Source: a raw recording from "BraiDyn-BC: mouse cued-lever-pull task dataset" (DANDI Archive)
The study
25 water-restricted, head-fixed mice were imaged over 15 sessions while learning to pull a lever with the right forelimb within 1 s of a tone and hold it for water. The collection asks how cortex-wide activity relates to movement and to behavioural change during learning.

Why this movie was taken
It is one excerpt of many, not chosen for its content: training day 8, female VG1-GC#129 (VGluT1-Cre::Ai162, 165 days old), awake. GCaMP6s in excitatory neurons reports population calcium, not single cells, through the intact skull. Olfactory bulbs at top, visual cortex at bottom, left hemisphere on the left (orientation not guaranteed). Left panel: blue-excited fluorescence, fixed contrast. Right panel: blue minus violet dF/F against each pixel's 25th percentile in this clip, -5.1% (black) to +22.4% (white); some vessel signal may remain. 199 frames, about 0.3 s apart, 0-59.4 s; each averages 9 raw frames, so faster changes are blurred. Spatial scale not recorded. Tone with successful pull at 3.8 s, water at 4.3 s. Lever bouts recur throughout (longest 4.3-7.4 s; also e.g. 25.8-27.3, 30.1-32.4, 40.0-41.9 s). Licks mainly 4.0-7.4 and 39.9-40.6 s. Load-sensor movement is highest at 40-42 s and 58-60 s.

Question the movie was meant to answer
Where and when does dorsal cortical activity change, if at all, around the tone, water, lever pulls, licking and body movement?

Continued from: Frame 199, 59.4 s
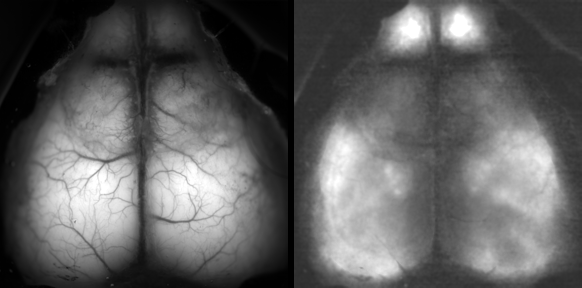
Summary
Excitatory neurons in the dorsal cortex switch repeatedly between two loosely organised networks, and the switching follows the mouse's own lever movements. One network covers presumed limb, face and barrel cortex, with the olfactory bulbs. The other joins retrosplenial and medial frontal cortex, intermittently with visual cortex. Averaged over the 15 lever bouts from 4.3 s on, midline cortex is raised from about 0.9 s before onset and falls after it, while limb cortex, face cortex and bulbs are low before onset and rise within 0.3-0.9 s. Visual-midline bursts peaked at 18.3, 21.3, 24.9, 30.0, 38.4, 39.6, 51.3-51.6 and 52.5 s; six of these eight came less than a second before a pull. Several pulls lacked a strong burst (10.4, 35.4, 57.0 s). Visual cores often dropped first and deepest, leaving midline cortex active (21.9 s). The networks mix: barrel cortex joined the midline pattern at 51.6 s, and visual neurons joined the body-sensing state at 57.3 s. A near cortex-wide rise began with the 57.0 s bout and lasted to the end (59.4 s). Preparation or attention, thalamic input, arousal and movement feedback could drive these shifts. The fast visual swings appear in the blue-excited signal itself, so blood correction explains little of them.

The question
The movie answers partly. Retrosplenial, medial frontal and left visual cortex rose slightly between tone and pull (3.9-4.2 s), then parietal cortex rose broadly on both sides (4.5-5.1 s); tone, licks, pull and water overlap and occur once, so their effects cannot be separated. Around lever bouts the clearest changes are a midline rise before and a limb, face and bulb rise after. Left limb cortex gained more than right in some pulls (40.5 s), but the average difference is only about 1 percentage point. Lateral frontal cortex rose before licking near 40 s (39.3 s), and face cortex with it (40.2 s). Load-sensor movement, read in 2 s steps, goes with limb cortex, face cortex and bulbs, and not with midline or visual cortex. Limb cortex still went dark within a bout (31.8 s). Averaging, slow GCaMP6s and missing whisker, eye and pupil data prevent firm attribution. Two other sessions of this mouse also show limb cortex and bulbs low before bouts and a midline rise around onset.

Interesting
1. Midline and often visual cortex become active shortly before self-paced pulls. This could be preparation, attention or an eye movement. I am moderately sure of the timing, not of the cause; other mice show cortex-wide changes before self-paced pulls, though less in visual cortex (PMC9671502). Full-rate imaging with eye video over many pulls, and silencing of retrosplenial cortex before them, would test it.

2. Visual bursts collapse from the core outward, undershoot and sometimes rebound (21.3-22.5, 51.6-52.5 s). Thalamic withdrawal with cortical inhibition, then rebound firing, could explain this. Large, brief, bilateral events also occur as aberrant activity in some GCaMP6 lines, usually in anterior-lateral cortex (PMC5604087), so they need excluding here. Visual thalamus and cortical field-potential recordings would test both.

3. Bulb activity rises with limb and face cortex, about 0.3 s later, and falls before pulls, with exceptions (56.4 s). Sniffing and whisking share brainstem circuits (PMC4887653), so linked sniffing is likely, but motion or blood could contribute. Respiration and whisker video, then nostril block and a GFP control, would separate these.

4. Retrosplenial cortex opposes limb cortex weakly and barrel cortex not at all (51.6, 56.4 s), suggesting that the opposition is region-specific. Confidence is low to moderate, since area borders are inferred. Sensory mapping and partial correlations controlling for movement across sessions and mice would test it.

